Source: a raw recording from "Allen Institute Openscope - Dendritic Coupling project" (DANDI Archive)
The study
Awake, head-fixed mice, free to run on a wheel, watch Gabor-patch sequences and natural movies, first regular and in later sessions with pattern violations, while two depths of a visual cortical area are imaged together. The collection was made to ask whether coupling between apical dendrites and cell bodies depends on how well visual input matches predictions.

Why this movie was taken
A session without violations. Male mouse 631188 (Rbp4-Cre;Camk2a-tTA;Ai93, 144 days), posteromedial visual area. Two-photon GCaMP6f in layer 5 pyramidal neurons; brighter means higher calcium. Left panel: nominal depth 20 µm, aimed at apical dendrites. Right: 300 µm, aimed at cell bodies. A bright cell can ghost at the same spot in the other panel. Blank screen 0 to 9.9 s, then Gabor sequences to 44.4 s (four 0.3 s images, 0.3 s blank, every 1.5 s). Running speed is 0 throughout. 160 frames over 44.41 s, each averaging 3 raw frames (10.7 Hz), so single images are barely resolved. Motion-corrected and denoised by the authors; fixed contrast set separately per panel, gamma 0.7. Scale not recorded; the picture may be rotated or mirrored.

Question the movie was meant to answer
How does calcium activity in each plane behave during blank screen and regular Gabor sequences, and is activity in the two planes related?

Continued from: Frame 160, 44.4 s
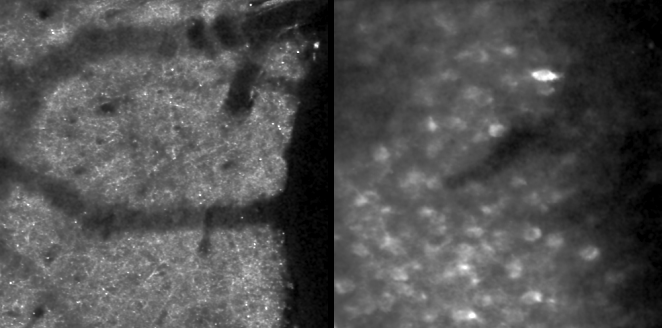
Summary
Layer 5 pyramidal neurons combine mainly local and feedforward input near the soma with feedback and modulatory input in their layer 1 tufts. Back-propagating spikes and dendritic calcium spikes link the two compartments. Here the mouse sat still and the population stayed sparsely active, with small, shifting sets of cells probably firing brief bursts while most kept a steady calcium level. The busiest period came under the blank screen, from 4.2 to 6.4 s, when about seven deep-plane regions and four to five tuft regions were active per frame, against about one of each during the Gabor period. It included two neighbouring somata and about ten other regions at 4.5 s, and branched tuft processes with a dense-cell soma at 5.9 s. When Gabor sequences began at 9.9 s, no population-wide rise followed; the upper paired soma had started its bout at 9.5 s. The soma beside the deep vessel burst at 13.7, 35.8 and 36.6 s, each time with an elongated tuft process active, then took over three seconds to settle. A corner tuft cluster fired repeatedly between 15.4 and 33.5 s. A forked tuft process was active at 37.4, 39.7 and, with many segments, 42.2 s, each time with a deep body at the field edge. By 44.4 s the upper paired soma was bursting again.

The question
The movie answers partly. Activity is sparse in both planes for most of the blank screen and the Gabors, with one coordinated episode in the blank (4.2 to 6.4 s). The number of active regions shows no reliable dependence on position within the Gabor sequence in either plane. A weak or cell-specific visual response could be missed, and the blank lasts only 9.9 s, so the quieter Gabor period need not be an effect of the stimulus. The planes are related: frames with more active somata have more active tuft segments (correlation 0.49; 0.12 is the upper limit expected from time-shifted data), and this holds during the Gabors alone (0.35 against 0.16) and in two other recordings of this mouse. The best single matches are the forked process with the edge body (37.4 to 42.7 s) and the elongated process with the soma beside the deep vessel (13.7 to 14.2 s, 35.8 to 37.7 s), although a touching neighbour also fits the latter. Other events appear in one plane only (corner tuft cluster from 15.4 to 33.5 s; soma at 7.8 s). In mouse V1 about 40% of layer 5 somatic transients fade before the tuft, while only 1.4% of tuft events lack a somatic one [PMC6974354], so tuft-only events here more likely reflect unsampled somata than decoupling. Shared cell identity is unproven, and which compartment leads is unresolved.

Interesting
1. Adjacent somata burst together once, at 4.5 s, and otherwise apart: the lower paired cell dominates at 5.3 s, the upper alone at 10.6, 36.9 and 44.4 s. Proximity may not mean shared drive, perhaps because their inputs or projection subtypes differ. I am confident they diverge, but not why. Paired patch recordings and retrograde labelling could test this.

2. The forked tuft process brightened alone or nearly so at 37.4 and 39.7 s and with segments on both sides at 42.2 s, when the edge body was also brightest. The extent of tuft invasion may grade with the strength of the somatic burst. My confidence is moderate that tuft and body belong together and low for grading, because the body is cut off and several cells could contribute. Sparse labelling with fast volumetric imaging, plus local NMDA-receptor block, could test it.

3. The soma beside the deep vessel stays brighter than its neighbours between bursts and its calcium falls slowly after 37.7 s. It may fire tonically, buffer calcium differently or carry more indicator. The brightness is clear, the cause uncertain. Cell-attached recording during imaging, with a calcium-insensitive reference fluorophore, would separate these.

